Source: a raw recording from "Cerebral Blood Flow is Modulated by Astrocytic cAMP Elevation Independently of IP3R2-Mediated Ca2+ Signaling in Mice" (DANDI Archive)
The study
Astrocytes wrap the brain's blood vessels. The authors ask whether raising astrocyte cAMP changes vessel diameter, and whether this needs calcium release through the IP3 receptor type 2 (IP3R2). bPAC, a bacterial enzyme that makes cAMP under blue light, was expressed in mouse cortical astrocytes by AAV.

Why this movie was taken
It is one of many recordings comparing IP3R2 knockout with wild-type mice; nobody chose it for what it shows, so it may be uneventful. An awake male knockout, 15 weeks old, with bPAC in astrocytes; somatosensory cortex from above, one-photon macroscope. Left: fluorescence of Pink Flamindo in astrocytes, which brightens as cAMP rises; vessels are dark and single cells are not resolved. Right: smoothed change from the first 18 s (mid-grey none, white +12%, black -12%). Blue light is on from 18.9 to 19.9 s; the even flash then is light leaking into the camera. The clip is an excerpt, 0 to 119.2 s, 150 frames about 0.8 s apart, each averaging four raw frames taken at 5 Hz. Motion and bleaching are not corrected; blood volume, movement and bleaching also change brightness. Scale not recorded; the view may be rotated or mirrored.

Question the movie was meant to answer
Without IP3R2, do indicator brightness or the vessels change after the light pulse, and if so where, when and for how long?

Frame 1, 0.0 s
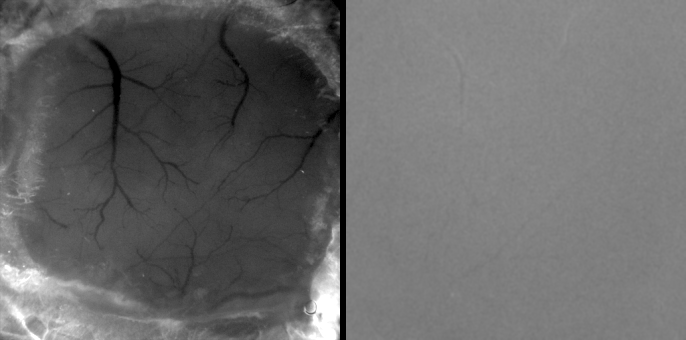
Astrocytes tile this awake mouse's somatosensory cortex and press endfeet against its blood vessels, so a chemical change inside them can reach the smooth muscle that sets vessel diameter. Their fluorescence here is Pink Flamindo, pooled over many cells and probably weighted toward the upper cortex; pial vessels branch across it as dark trees because blood carries no indicator and haemoglobin absorbs light. Whether each trunk is an artery or a vein cannot be settled from shape alone.

In astrocytes generally, noradrenaline and other signals raise cAMP through G-protein-coupled receptors, and many of the same cells release calcium from the endoplasmic reticulum through IP3R2. The coming blue pulse should make bPAC produce cAMP directly, bypassing those receptors, in an animal lacking IP3R2. Any vessel response would therefore not need that calcium route, although calcium entry by other paths remains possible.

For now the cortex is at rest: the change map is almost uniformly mid-grey, so indicator brightness across the astrocytes sits close to its pre-stimulus average. Faint paired light and dark lines follow the larger vessels, which probably reflects slight brain movement, though small spontaneous diameter changes, common in awake animals, could contribute. This sets the baseline for the pulse.

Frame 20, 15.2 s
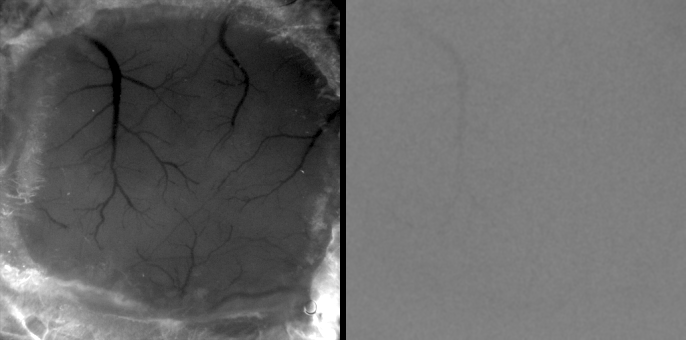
The cortical vessels fluctuate on their own before any blue light arrives, so the baseline is less restful than I first described. By 2.4 s several pial trees brighten along their trunks and branches while the astrocyte-rich tissue between them barely changes. At 4.8 s the signal persists mainly in the largest trunk and its nearer branches, with a slight brightening of the wider field, and by 8.0 s it has reversed to a faint darkening.

Because blood carries no indicator, brightening inside vessels most simply means less absorption, from less blood or more oxygenated blood, as can follow a bout of movement or arousal in awake mice. A small focus shift could also spill tissue light into the vessels, and faint edge lines at the window margin at 4.8 s favour some movement then.

From 10.4 to 15.2 s the tissue sits near baseline, with no sustained Pink Flamindo rise. A later vessel response must exceed or outlast these few-second swings.

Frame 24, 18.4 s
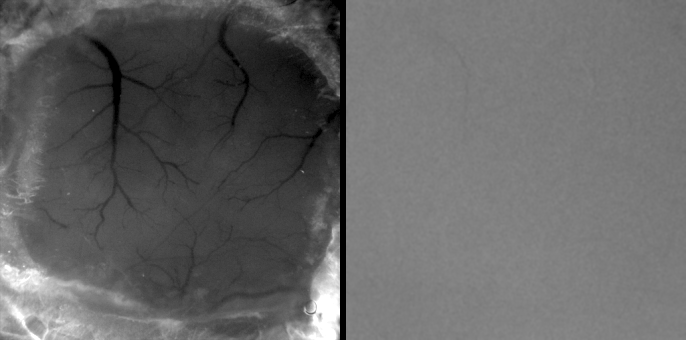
The cortex goes into the blue pulse quietly. Between 15.2 and 18.4 s the astrocyte-rich tissue stays within about frame-to-frame flicker of its baseline, so Pink Flamindo gives no sign of a spontaneous cAMP rise before bPAC is activated.

The largest pial trunk and its nearer branches remain very slightly darker than their reference, most clearly at 16.0 s, and by 18.4 s only a faint line along the upper trunk is left. Slightly more blood, or less oxygenated blood, would do this. However, the reference average includes the early vessel brightening, so part of the darkening may simply be the trunk sitting at its resting level. No vessel visibly changes calibre, although small changes would be hard to see at this magnification.

The vessels have therefore settled from their earlier swings, which makes a change after the pulse easier to recognise, but those swings still set the size it must exceed.

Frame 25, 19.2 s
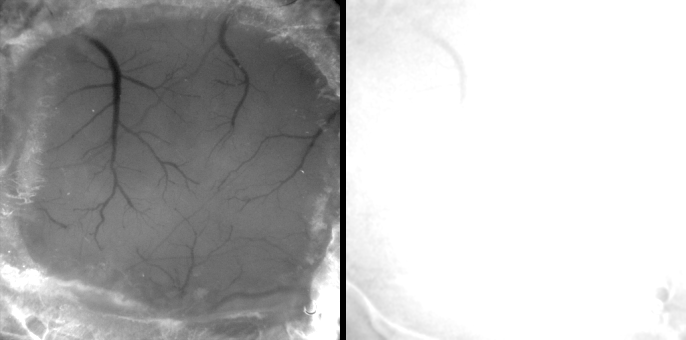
The astrocytes are now receiving the blue pulse, which should switch on bPAC and start it converting ATP to cAMP without any receptor or IP3R2. The frame does not show that cAMP. The abrupt brightening across cortex and surrounding rim is the expected light leak, and it saturates most of the change map, so any early Pink Flamindo rise is hidden beneath it.

The pial trees keep their layout and show no obvious calibre change. The upper part of the largest trunk brightens less than the tissue beside it, probably because haemoglobin absorbs blue light strongly. This is not evidence of constriction or dilation.

In other work, photoactivated bPAC stays active for some seconds after the light ends, so cAMP can keep building in the dark. The useful test is therefore whether the tissue stays brighter than baseline once the leak is gone, and whether the vessels change after that.

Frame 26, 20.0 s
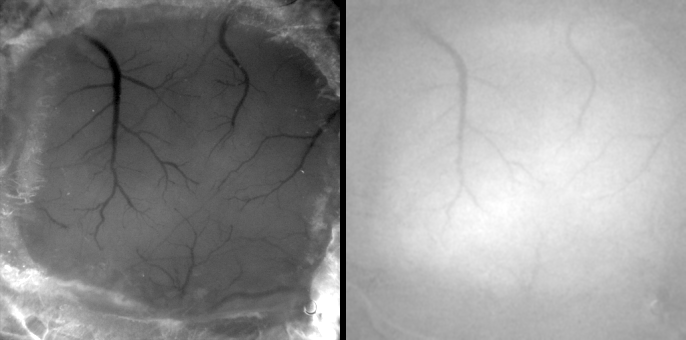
The astrocytes have just come out of the blue pulse, and in the lower-central cortex they have probably already begun to brighten, since bPAC has had about a second to make cAMP. Brightness falls from saturating the map to about 11% above baseline there, 7% in the upper cortex and 3 to 4% on the non-cortical rim. The average probably includes the last fraction of the pulse, so leaked light lifts the whole view, rim included. The leak was spread fairly evenly during the pulse, however, so it does not easily explain a rise about three times larger in the lower-central cortex than on the rim. An early Pink Flamindo rise is the likelier cause of that maximum, although this frame cannot say how large it is.

The pial trees now stand out as darker than the tissue, yet even the largest trunk is not below its own baseline; it has simply gained less light, as absorption by haemoglobin would predict. This is therefore not a vascular response, and no trunk visibly changes calibre. The first fully dark frames must show whether the tissue brightening remains.

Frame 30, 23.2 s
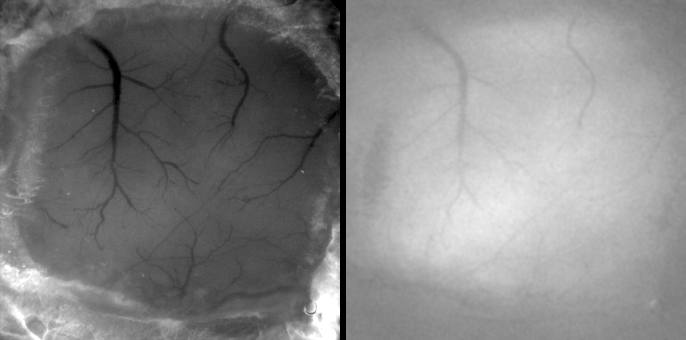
The astrocytes now show a signal that outlasts the light pulse, as expected if bPAC has raised their cAMP. From 20.8 to 23.2 s the non-cortical rim falls back to between 0 and 3% above baseline while the cortex stays about 10% brighter lower-centrally and 5 to 6% in its upper part, so leak no longer explains it. Calcium release through IP3R2 is evidently not needed. Pink Flamindo is built on mApple, whose sensors can brighten under blue light alone [PMC11095934], but in cultured cells blue light raised Pink Flamindo little without bPAC [PMC5544736]; a bPAC-free control is still needed to say how much is cAMP. The signal is near its height at 20.8 s, peaks at 21.6 s and eases slightly by 23.2 s. That early peak is plausible for cAMP, since in neurons bPAC-driven cAMP currents peak about a second after a flash [PMC8522238].

The pial trees almost merge with the brightened tissue at 20.8 and 21.6 s, then stand out darker again. Blood content or oxygenation may have changed, but similar swings preceded the pulse. At 23.2 s a fine oblique vessel darkens across the lower cortex, perhaps filling with more blood; it needs to persist to count as dilation.

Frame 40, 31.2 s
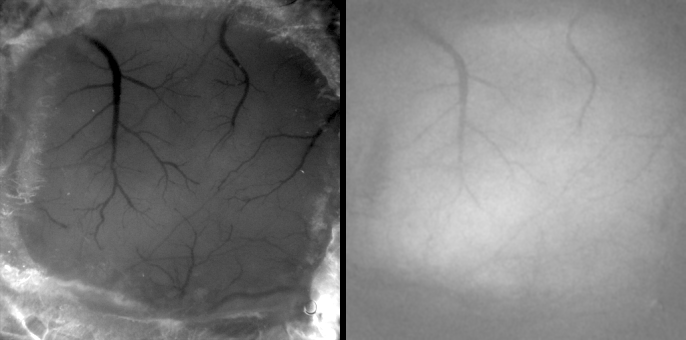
The astrocytes hold most of their raised signal through about 11 s after the pulse, far longer than the light leak. The lower-central cortex stays about 9 to 10% above baseline until about 30 s while the rim stays within 3%. This fits cAMP that bPAC makes about as fast as phosphodiesterases clear it, although direct photoactivation of Pink Flamindo is not excluded.

The pial vessels fluctuate around a level roughly one point below the tissue. The largest trunk is darkest at 24.0 s, nearly merges with the tissue at 25.6 to 29.6 s, partly re-emerging at 28.8 s, and stands out clearly again at 31.2 s. Unchanged vessels could show the steady part of that difference, because some of the light over a vessel does not come from the indicator and does not rise with it. At 24.0 and 31.2 s the whole view also dims a little; more blood, or less oxygenated blood, would absorb more light in both tissue and vessels, so that dimming need not mean falling cAMP.

The fine oblique vessel fades and then returns, so it fails the persistence test for dilation. No calibre change is visible: the trunk's middle part and the main branches keep their apparent width to within about 2%.

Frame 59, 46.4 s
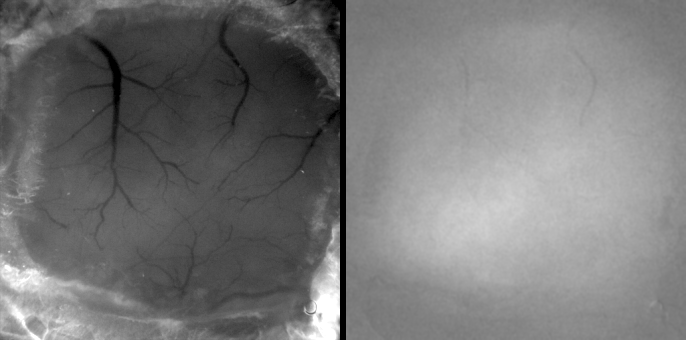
The astrocytes are now losing part of their raised signal, probably because phosphodiesterases clear cAMP faster than the deactivating bPAC makes it. The lower-central cortex eases from about 9 to 10% before 31 s to between 8 and 9% for most of the time until 43 s, then falls to 7% by 46.4 s, 26 s after the pulse; the upper cortex slips from about 4.5 to 2.5% in that last step. Part of the step is shared by the rim, so a passing rise in light absorption by blood probably deepens it. Relaxation of photoactivated Pink Flamindo or bleaching could also contribute.

The largest trunk and its branches stay dark at 31.2 and 33.6 s, fade by 36.0 s and almost disappear by 38.4 to 40.0 s. The upper trunk then brightens above the tissue at 42.4 and 43.2 s, darkens again at 44.0 to 45.6 s and is nearly neutral at 46.4 s. Less and then more absorbing blood would do this within seconds, as in the swings before the pulse. As the tissue signal falls, the average gap between trunk and tissue shrinks with it, as it would if the vessels themselves had not changed, so no sustained dilation is evident.

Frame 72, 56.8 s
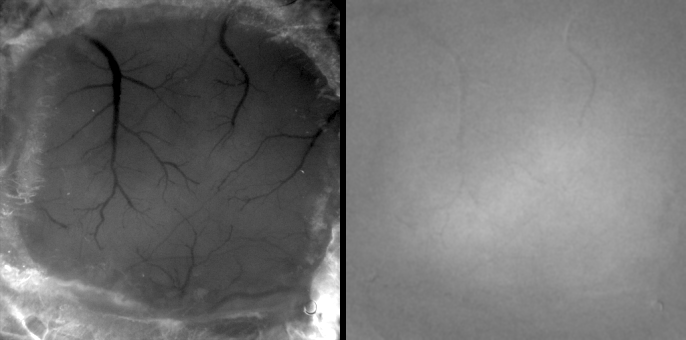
The astrocytes keep losing their raised signal, as expected if phosphodiesterases now clear cAMP faster than bPAC replaces it. The lower-central cortex drifts from about 7% to 6.5% by 51 to 52 s, then drops to between 5 and 6.5% and reaches 4.6% at 56.8 s. By then, 37 s after the pulse, the upper cortex is close to baseline and a weaker elevation runs obliquely from the lower-central cortex toward the centre-right. The former maximum has faded most, so the field is more even. Relaxation of photoactivated Pink Flamindo or slowly rising blood content could contribute.

The pial vessels again swing without a sustained direction: the largest trunk brightens at 47.2 s, darkens at 49.6 to 50.4 s and most clearly at 52.8 s, begins to brighten at 54.4 s, joins nearly every tree in brightening at 55.2 s, and is faintly dark again at 56.8 s. The tissue brightens at 47.2 and 55.2 s as well. Such brief, network-wide reversals resemble the 2.4 s swing before the pulse. The vessels lose contrast without smearing or moving sideways, so a passing fall in blood content or rise in oxygenation is likelier than a focus shift. No lasting calibre change is visible.

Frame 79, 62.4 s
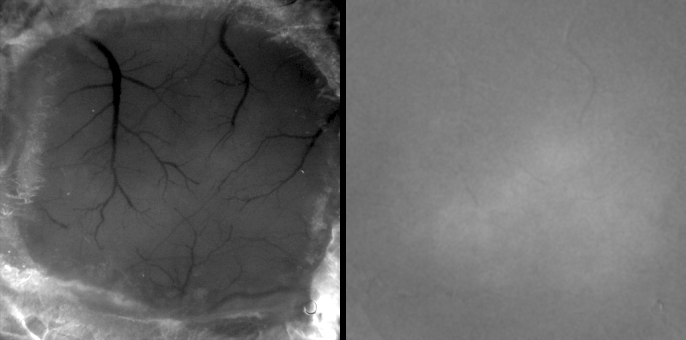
The astrocytes' raised signal shrinks further, which fits cAMP continuing to be cleared, but falling cAMP is probably not the whole cause. The tissue dims mainly from about 59 s, and by 62.4 s, some 42 s after the pulse, the upper cortex is at or slightly below its baseline. What survives is a weak oblique band, clearest in a lower-central patch and a centre-right patch. A return of cAMP to rest should stop at baseline, and the non-cortical rim also looks slightly darker, so bleaching probably contributes more than I allowed earlier. More absorbing blood in the tissue could add to the dimming within the cortex.

The largest pial trunk and its branches darken at 57.6 s but blend back into the tissue by 58.4 s, another swing too brief to count as dilation. The neighbouring trunk keeps a paired light and dark edge, which favours a small displacement over a change in calibre. No sustained vessel response has appeared.

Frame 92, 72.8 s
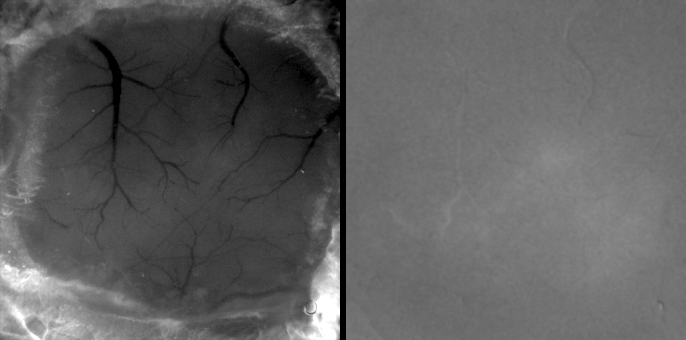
The astrocytes have now lost most of their post-pulse signal, consistent with cAMP nearing rest about 53 s after bPAC was activated. The loss is clearest between 69.6 and 71.2 s: the lower-central patch almost vanishes, while a weak centre-right patch and a diffuse patch farther toward the lower-right margin remain. The upper cortex sits slightly below baseline, so bleaching or more absorbing blood probably adds to the decline, and the remaining contrast cannot be read as cAMP alone.

At 64.0 s nearly every pial tree brightens, along with the tissue, and this reverses by 65.6 s, much like the swings at 2.4 and 55.2 s. A passing fall in absorption by blood fits this best, because the vessels pale without smearing or moving sideways; sustained constriction does not. The largest trunk's winding distal branch behaves differently: it is slightly paler than before the pulse in most frames, clearly at 69.6, 72.0 and 72.8 s but not at 71.2 s, and the middle stretch of it looks about 6% narrower. Slight narrowing there is possible, but the size is close to what the image can resolve and no calibre change is visible by eye.

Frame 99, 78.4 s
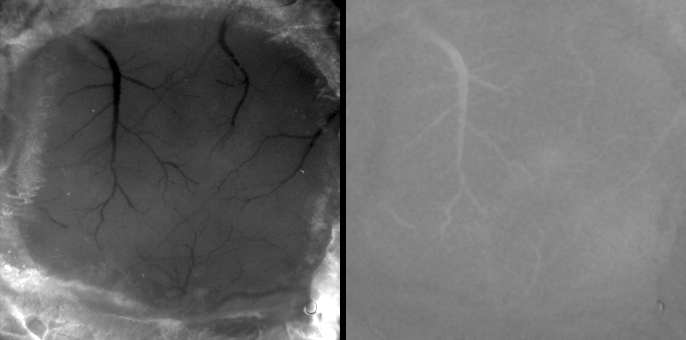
The pial vessels swing again, this time more strongly than in recent intervals, while the astrocytes add no new cAMP signal that can be separated from the swing. The trees brighten across much of the network at 75.2 s, fade to paired edge lines along the largest trunk at 76.8 s and nearly merge with the tissue at 77.6 s. By 78.4 s the largest trunk and its branches are clearly brighter, the neighbouring trunk only weakly so.

The tissue and non-cortical rim brighten in that same 0.8 s step, and a dark strip appears along one cortical margin, so a slight displacement probably accompanies it. Displacement or defocus alone would smear or shift the vessels, yet they mainly lose contrast while keeping their outlines. A brief fall in blood content or rise in its oxygenation is therefore the likelier cause, as can follow a movement in an awake animal. A few percent of narrowing for that moment cannot be excluded, but the change is too brief to be a sustained constriction.

The weak centre-right and lower-right patches persist, so a little indicator signal may remain, but the field-wide jump cannot be read as renewed cAMP production.

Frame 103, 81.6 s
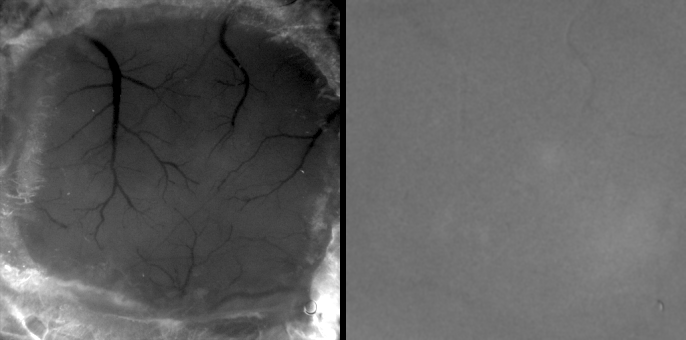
The largest pial vessel tree relaxes back to its baseline over about 3 s, so this was another transient and not a lasting response to the astrocytes' cAMP. Its brightening weakens first in the distal branches, lingers along the upper trunk and nearby side branches at 80.0 s, leaves only fine edge lines at 80.8 s, and is almost gone by 81.6 s.

That graded decline fits blood content or oxygenation recovering after a brief fluctuation better than a single positional jerk. The tissue and rim dim alongside it, as they would if blood throughout the view absorbed more light again, although slow resettling of the brain could add to that. No trunk visibly changes calibre.

The small centre-right patch and the broader lower-right patch survive while their surroundings fall slightly below baseline. Some raised cAMP may remain in astrocytes there, about 62 s after the pulse, but uneven bleaching or blood content could leave the same contrast.

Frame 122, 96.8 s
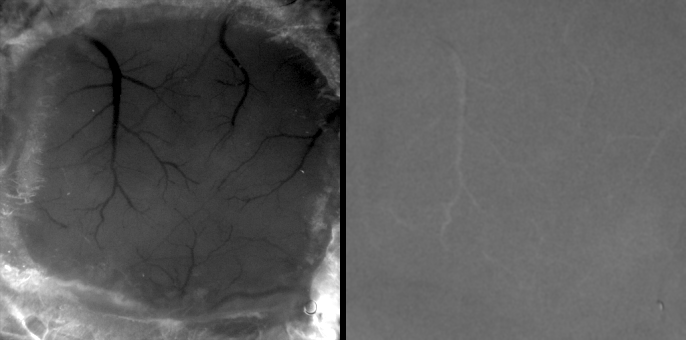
The astrocytes have now lost nearly all of their localized post-pulse signal, so any cAMP bPAC added is close to undetectable about 77 s after the light. The centre-right patch stands about 0.6 points above its surroundings at 86 s and about half that, barely visible, by 96.8 s; the broader lower-right patch also fades to a trace. The whole field, including the rim, drifts further below baseline, which points to bleaching or more absorbing blood more than to falling cAMP.

The pial vessels still swing in both directions. The trees brighten at 85.6 s, the largest trunk turns dark at 87.2 s as tissue and rim dim by about 1%, the trees brighten again at 88.8 to 90.4 s together with tissue and rim, and the trunk is faintly dark at 94.4 s. The shared dimming and brightening of vessels and tissue fits more and then less absorbing blood. By 95.2 to 96.8 s the winding distal branch, and then the trunk and the tree near the cortical margin, brighten against darker tissue. Less or better-oxygenated blood or slight narrowing could do this, but these few frames do not show sustained constriction of the trunk.

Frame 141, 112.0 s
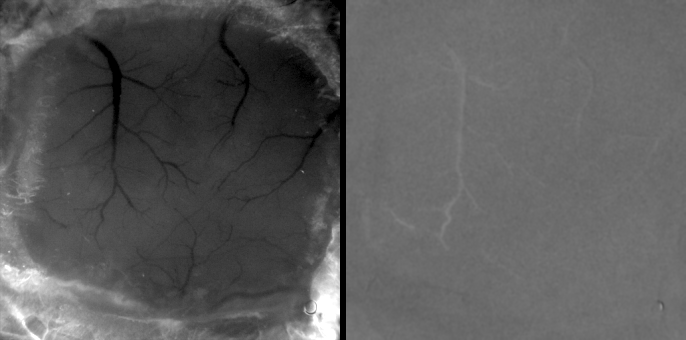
The pial vessels keep reversing direction while the astrocytes show no renewed cAMP rise, so the trunk's late signal is still fluctuation about rest. The largest trunk is darker than its reference at 99.2 s, brightest at 100.8 s, dark again at 104.0 s, bright again at 106.4 s as nearly every tree pales and the tissue brightens by more than 1%, dark at 108.0 to 111.2 s, then bright to its distal branches at 112.0 s. Spontaneous changes in blood content or oxygenation, shared by vessels and tissue, would do this, and the repeated darkening rules out one continuous constriction of the trunk.

The winding distal branch does not follow the trunk fully: at 108.8 and 109.6 s it is pale while the trunk is dark, and it is at or above its own reference in every frame here. Less blood in that branch or slight narrowing is therefore possible, though no calibre change is visible by eye.

The faint centre-right and lower-right patches linger to about 104 to 108 s before evening out. The field-wide deficit stops deepening after about 100 s, so bleaching alone probably does not explain it and more absorbing blood may contribute.

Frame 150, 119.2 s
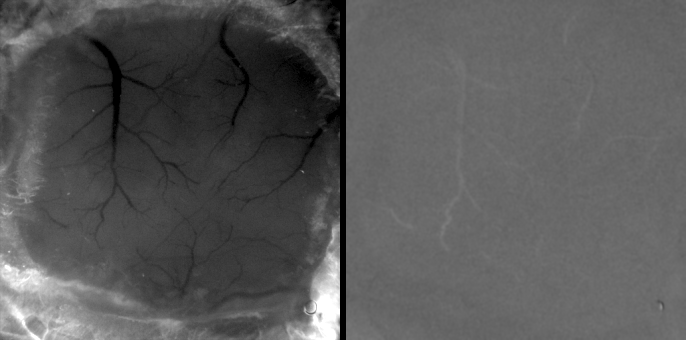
The cortical vessels end the clip still fluctuating, and the astrocytes show no renewed cAMP rise: tissue and rim stay about 2% below baseline on average without falling further, so bleaching and more absorbing blood may both contribute. The pial trees brighten most at 112.8 s; the largest trunk fades by 113.6 s, turns faintly dark along its upper part at 114.4 s, brightens with the tissue at 115.2 s, darkens again at 116.8 s and is bright at 118.4 and 119.2 s. Reversals this fast suit brief changes in blood content or oxygenation better than a lasting change in smooth muscle tone.

The trunk's winding distal branch is more consistent. It stays paler than its pre-pulse level in nearly every frame, close to it only at 116.8 s; this paleness has built up slowly since about 50 s, and the middle stretch of the branch looks about 10% narrower than before the pulse. Slight narrowing or less blood there is possible, but the change is near the limit of resolution and has no unstimulated control.

Overall, without IP3R2, the indicator rose after the pulse and faded over about a minute or more, while no sustained response of the vessel network could be established; a slow, local paling of one distal branch is the only lasting vascular change.

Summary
Astrocyte endfeet wrap cortical vessels, so cAMP made inside astrocytes could alter signals reaching vascular smooth muscle. Here blue light drives bPAC to make cAMP directly, in an animal lacking IP3R2. Before the pulse, astrocyte-rich tissue stayed near baseline while the pial vessels already fluctuated (2.4 to 8.0 s). The light leak masked the response from 18.9 to about 20 s. From 20.8 s the cortex stayed brighter, about 10% lower-centrally and 5 to 6% in its upper part, while the non-cortical rim fell back, consistent with raised cAMP. The lower-central signal held at about 9 to 10% until about 30 s, eased to 8 to 9% by 43 s, halved by about 55 s and reached baseline near 71 s, probably as phosphodiesterases outpaced the deactivating bPAC. An oblique band remained at 56.8 s and weak patches at 78.4 s; the last traces lingered to about 105 s. Tissue and rim ended about 2% below baseline, a deficit that stopped growing after about 100 s, so bleaching and more absorbing blood may both contribute. The pial trees brightened and darkened repeatedly throughout. They paled without smearing or shifting appreciably, so brief changes in blood content or oxygenation fit better than focus or movement.

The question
Partly. Without IP3R2, Pink Flamindo brightness did rise after the pulse: it outlasted the leak from 20.8 s across the cortex, strongest lower-centrally, halved by about 55 s and was mostly gone by 72.8 s, with patches to about 105 s. The 20.0 s frame still carries some leak. How much was cAMP is uncertain without a bPAC-free control, although blue light alone raised Pink Flamindo little in cultured cells [PMC5544736]. For vessels, no sustained response of the network was established. In the ten seconds after the pulse the trunk's middle part and main branches kept their apparent width to within about 2%. Darkening at 24.0, 31.2 and 52.8 s and brightening at 42.4, 47.2, 55.2, 64.0, 78.4, 100.8, 106.4 and 112.8 s were brief, and swings preceded the pulse. The one lasting change was local: a winding distal branch of the largest trunk paled slowly from about 50 s to the end. Small diameter changes cannot be excluded, and one knockout cannot show whether IP3R2 matters.

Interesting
First, the indicator was already near its height at 20.8 s. In neurons, bPAC-driven cAMP currents peak about a second after a flash and halve in about 10 s [PMC8522238], so the early peak is plausible for cAMP, while the slower decay here suggests slower clearance in astrocytes or a sensor effect. Photoactivation of this mApple-based sensor could add to the first seconds. I am confident of the timing only after the leak ends. bPAC-free animals and a cAMP-insensitive sensor would separate these.

Second, the signal faded unevenly: the initial lower-central maximum gave way to an oblique band and then centre-right and lower-right patches. Astrocytes there may express more bPAC or clear cAMP more slowly; uneven light, bleaching or blood volume could mimic this. Confidence in a biological cause is low to moderate. Repeated pulses, expression maps and phosphodiesterase inhibition would test it.

Third, the largest trunk's winding distal branch ended paler than before the pulse, and its middle stretch looked about 10% narrower, even in frames such as 108.8 s when the trunk was dark. The same branch changed less in another recording of this mouse. This could mean slight narrowing or less absorbing blood, but the size is near the limit of resolution and confidence is low to moderate. Two-photon diameter measurements with no-light trials would decide.

